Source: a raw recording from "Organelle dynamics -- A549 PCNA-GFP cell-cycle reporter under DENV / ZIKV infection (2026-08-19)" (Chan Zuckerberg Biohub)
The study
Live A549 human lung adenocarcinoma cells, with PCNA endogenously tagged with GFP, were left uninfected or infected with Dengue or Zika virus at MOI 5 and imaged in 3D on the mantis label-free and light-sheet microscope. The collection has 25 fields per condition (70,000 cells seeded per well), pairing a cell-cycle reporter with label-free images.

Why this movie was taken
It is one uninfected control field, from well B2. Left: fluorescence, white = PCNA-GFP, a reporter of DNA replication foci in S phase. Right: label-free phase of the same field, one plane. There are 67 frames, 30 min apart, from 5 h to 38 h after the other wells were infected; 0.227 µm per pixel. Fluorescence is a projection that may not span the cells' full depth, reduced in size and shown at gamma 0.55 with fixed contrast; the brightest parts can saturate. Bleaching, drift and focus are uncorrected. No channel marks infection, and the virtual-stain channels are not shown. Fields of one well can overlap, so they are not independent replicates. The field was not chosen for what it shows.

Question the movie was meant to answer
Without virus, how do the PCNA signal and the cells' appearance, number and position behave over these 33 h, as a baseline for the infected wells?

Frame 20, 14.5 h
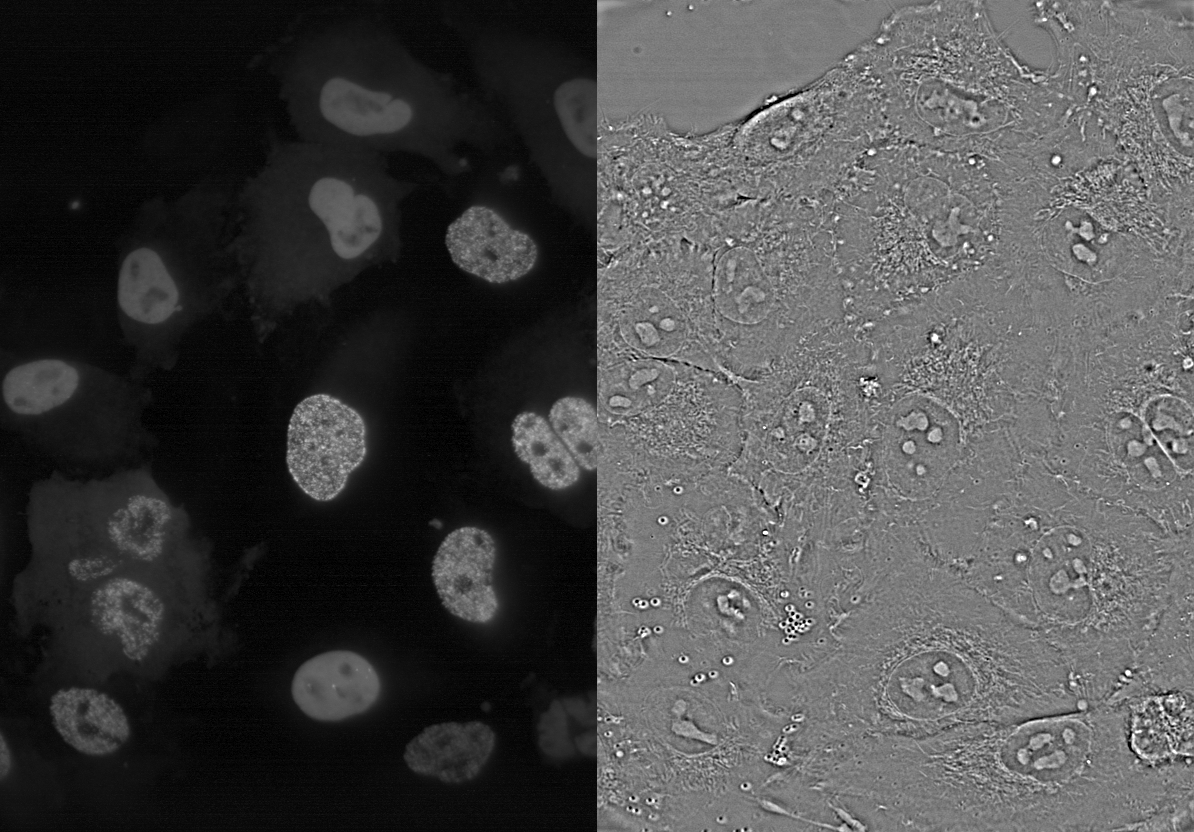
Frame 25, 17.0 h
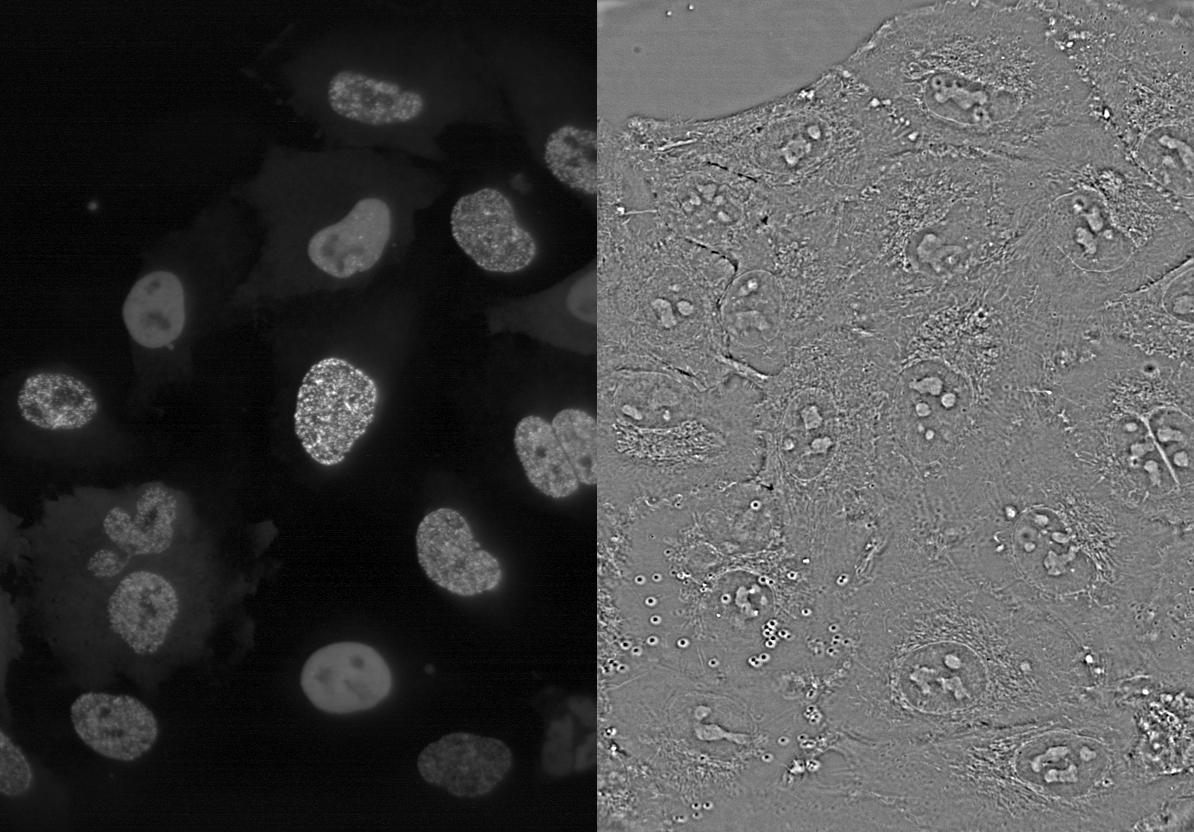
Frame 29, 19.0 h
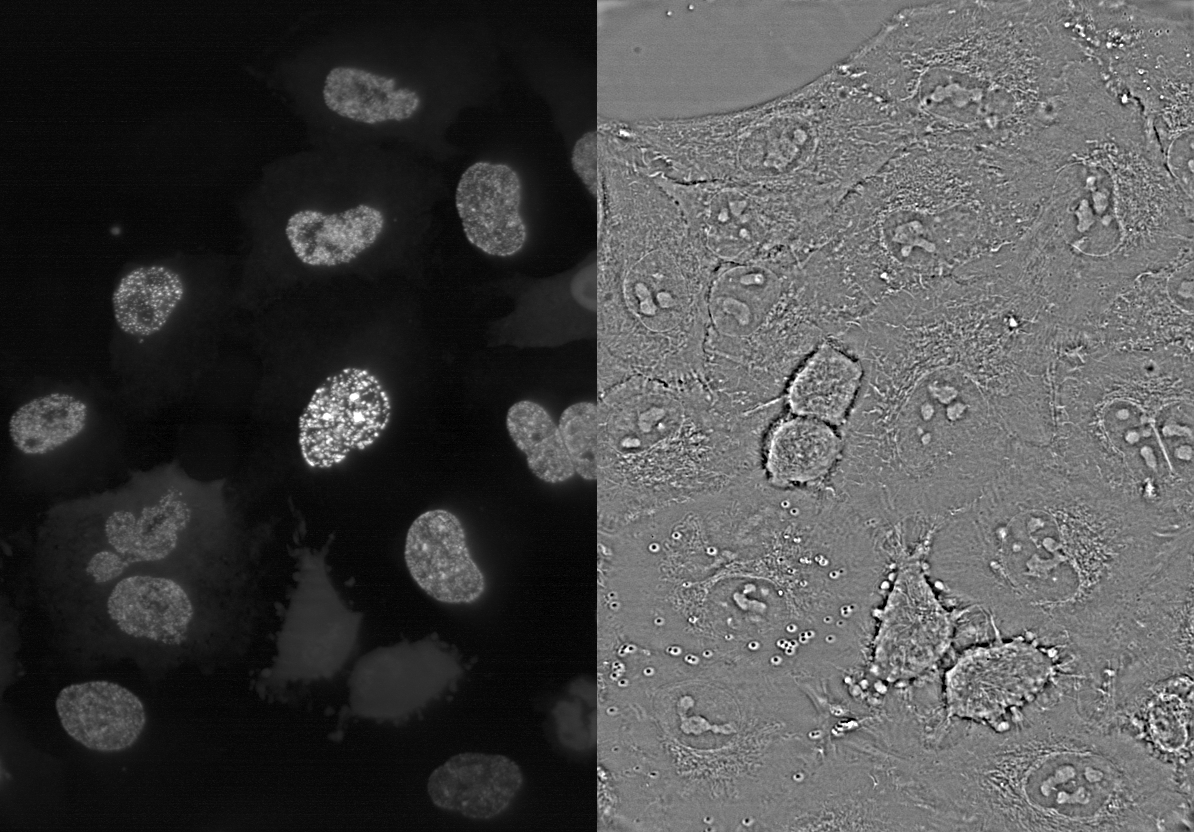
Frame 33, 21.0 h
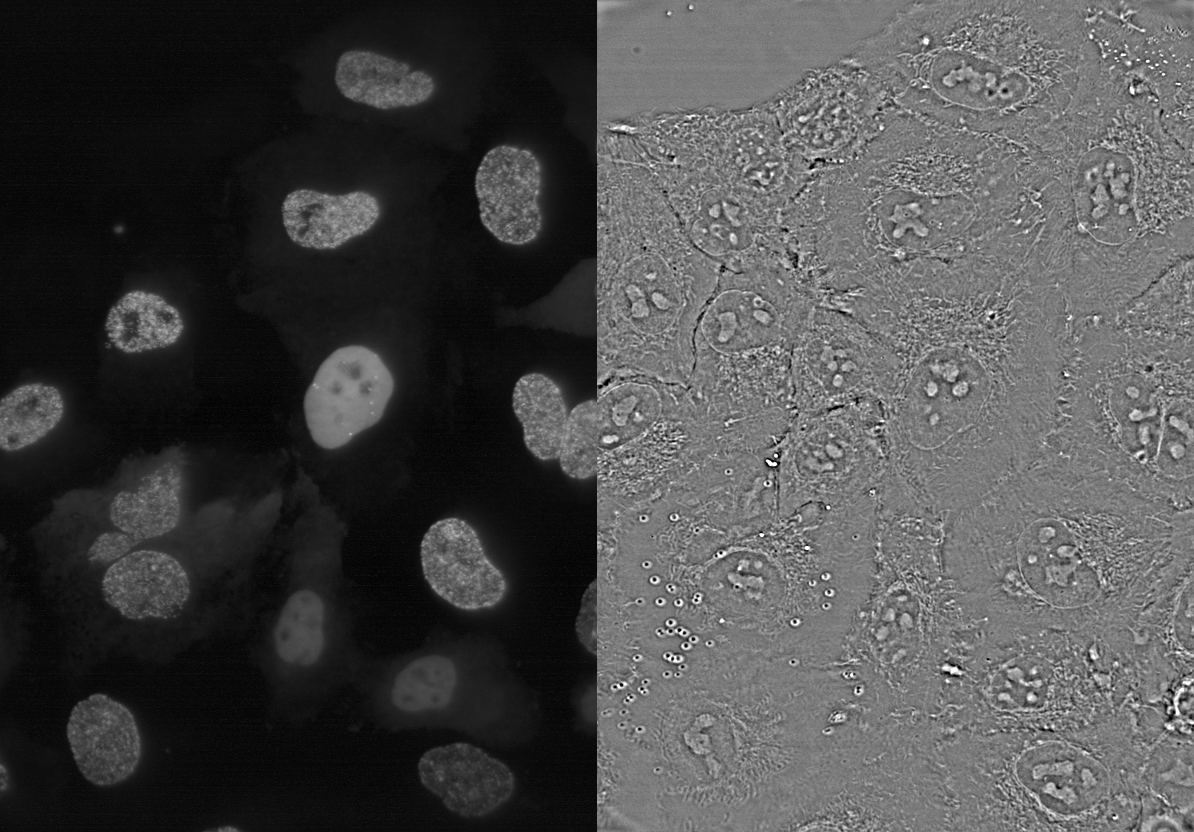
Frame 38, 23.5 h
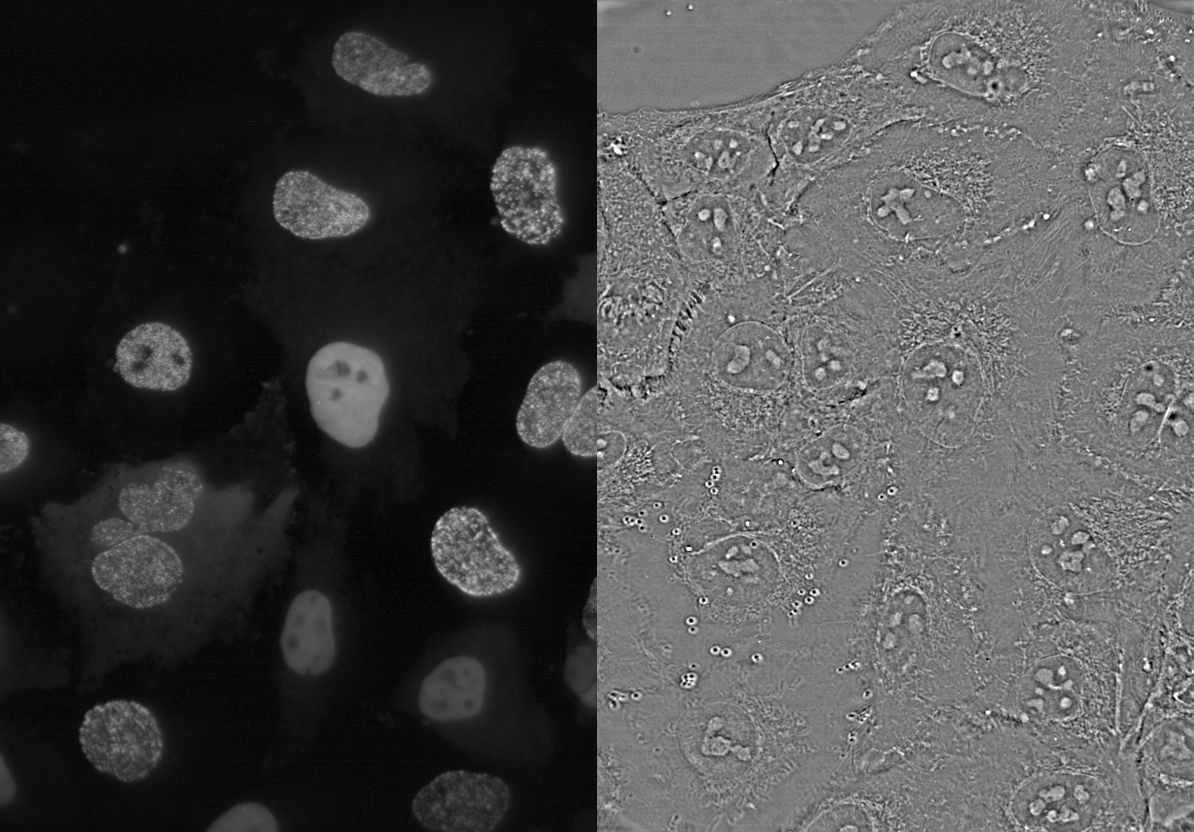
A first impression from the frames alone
Nuclei in one cytoplasm end S about 2 h apart, but enter one mitosis together and split three ways. Seen: the upper nucleus and fragment gain foci by 13.0 h, the larger nucleus by 13.5 h. The larger nucleus is smooth by 31.0 h, while its companion keeps foci through 32.0 h and clears by 33.0 h. One sphere forms at 35.5 h, its dark band forks at 36.0 h, and three lobes remain at 38.0 h. The first nucleus to start was the last to finish, although the nuclei seem to share cytoplasm. Inference: S exit is set locally by each nucleus's own DNA or import, while mitosis waits for the slowest nucleus, like a diffusible checkpoint signal. The paired nuclei at the right margin ended S within about half an hour of each other.

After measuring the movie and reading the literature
Nuclei sharing one cell finish copying DNA apart
In one uninfected lung cancer cell with several nuclei, one nucleus finished copying its DNA about two hours before its neighbour, yet both entered the same division, which split the cell into three lobes; comparison with 20 other cells gives no sign that the early nucleus was held back.

Untested first: DNA content, nuclear import, a membrane label and checkpoint inhibition cannot be examined in this movie, and the one available test of 'mitosis waits' came out against a visible delay.

One uninfected A549 cell at lower left carries a large nucleus, a lobed companion and a small fragment. The first reader's sequence is real in this one cell. Companion and fragment gain replication foci between 12.5 and 13.0 h; the large nucleus follows at 13.0-13.5 h. The large nucleus is smooth at 31.0 h, while its companion shows its strongest late foci at 32.0 h and is smooth only at 33.0 h (images). 'First to start, last to finish' is true, but its first half rests on one frame. Both nuclei lie in the same images, so bleaching, contrast or drift cannot set the order; a projection that misses depth could hide foci but would not produce the usual late-S sequence in each nucleus.

Both nuclei look mottled at 35.0 h, one body rounds at 35.5 h with a branched plate, and three lobes appear by 36.5 h. The left lobe later holds two nuclear outlines. One cytoplasm is well supported: signal between the nuclei stays at 44-50 units, while at a real border with the neighbouring cell it falls to 8-16. One ring reading at 12.5 h was unequal, and rounding loses about half the measured signal.

That S exit is timed nucleus by nucleus follows if the cytoplasm is shared; its cause is not measured. That mitosis waits for the slowest nucleus is not shown. In 20 other B2 cells or pairs the gap from S exit to rounding was 2.0-6.5 h, median 4.0 h. The early nucleus took 4.5 h, as long as or shorter than 9 of the 20; the late one took 2.5 h, which 4 of 20 matched or beat. An early nucleus acting alone could have divided at the same time. The B2 fields are one well and may overlap.

No second two-hour case appeared in five other movies, searched by eye. The right-margin pair differs by 0.5-1 h. In field 0043 a bud is smooth near 31.0 h, when its main nucleus still has many foci.

No paper accompanies the data. The nearest paper opened describes nuclei at different S/G2 stages within one cytoplasm, with mitosis sometimes starting before all finish (PMC6721583); tripolar division of a binucleate human cell is also in print (PMC5355243). What is left is a live per-nucleus timing in one untreated cell: a clean example of a known kind, and a reminder to score multinucleate cells per nucleus in this baseline.

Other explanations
1. Two touching or overlapping cells rounding together: about 7%. For: no membrane label; unequal ring reading at 12.5 h. Against: no signal gap between L and U where a true cell border falls to 8-16 units, one outline for 30 h, no phase boundary, one rounded body, one branched plate.
2. Projection or focus hides foci in one nucleus: below 5%. Against: each nucleus passes through large late foci, few foci, smooth, in adjacent frames.
3. No waiting: ordinary G2 counted from the early nucleus covers the lag. At least as well supported as active waiting (9 of 20 controls at 4.5 h or more).
4. Late foci in U are damage or repair rather than ordinary late S: about 15%. For: lobed nucleus with fragment. Against: pattern and clearance match L and mononucleate cells. No damage marker exists.

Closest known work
Nearest opened: PMC6721583: micronuclei in human lymphocytes and nuclei in fused CHO cells sit at different S/G2 stages in one cytoplasm; mitosis can start while some still replicate, and CDK1 inhibition lets them catch up. Same: asynchronous nuclei, shared mitosis. Differs: fixed cytogenetics, induced cells, and there mitosis does not reliably wait.
PMC5355243 (opened): a binucleate human cell divides into three, followed live. Differs: no S-phase timing in the passages read.
PMC6039720 (opened): replication restrains CDK1/PLK1 until PCNA foci vanish. Differs: multinucleate cells not found in the passages read.
PMC8986533 (opened): PCNA live imaging of S phase in newly tetraploid human cells; the passages read give no nucleus-to-nucleus lag. Its reference list names Nano 2019, 'Cell-cycle asynchrony generates DNA damage at mitotic entry in polyploid cells', by title perhaps the nearest; not opened, a lead only.
Left as new: only a live per-nucleus timing in one untreated A549 cell, onset within one frame and exit 2 h apart with the order reversed.

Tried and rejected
Integrated PCNA before and after rounding as proof of one cell: rejected, about half the signal is lost in the projection. Threshold segmentation for nuclear size: L 3,882, U 2,702, fragment 326 px at 15.5 h, but the nuclei merge by 22 h and area is not DNA content. Repeats sought and not found: lobed nuclei in 0122 and 0072, a second lobed nucleus in 0043 that clears in one frame, the right-edge lobed nucleus of the Dengue field, which leaves the field.
Automatic G2 timing: three hits in 0122 were excluded after viewing the strips: one nucleus leaving the left edge (0.5 h), and two given as 8.0 h whose rounding the strips do not reach (kept only as 7.5 h or more). Cells that had not divided by 38 h have no gap, which biases the control short and so, if anything, in favour of waiting. One 0072 gap (3.5 h) may be 4.0 h. A last literature search was refused for quota.

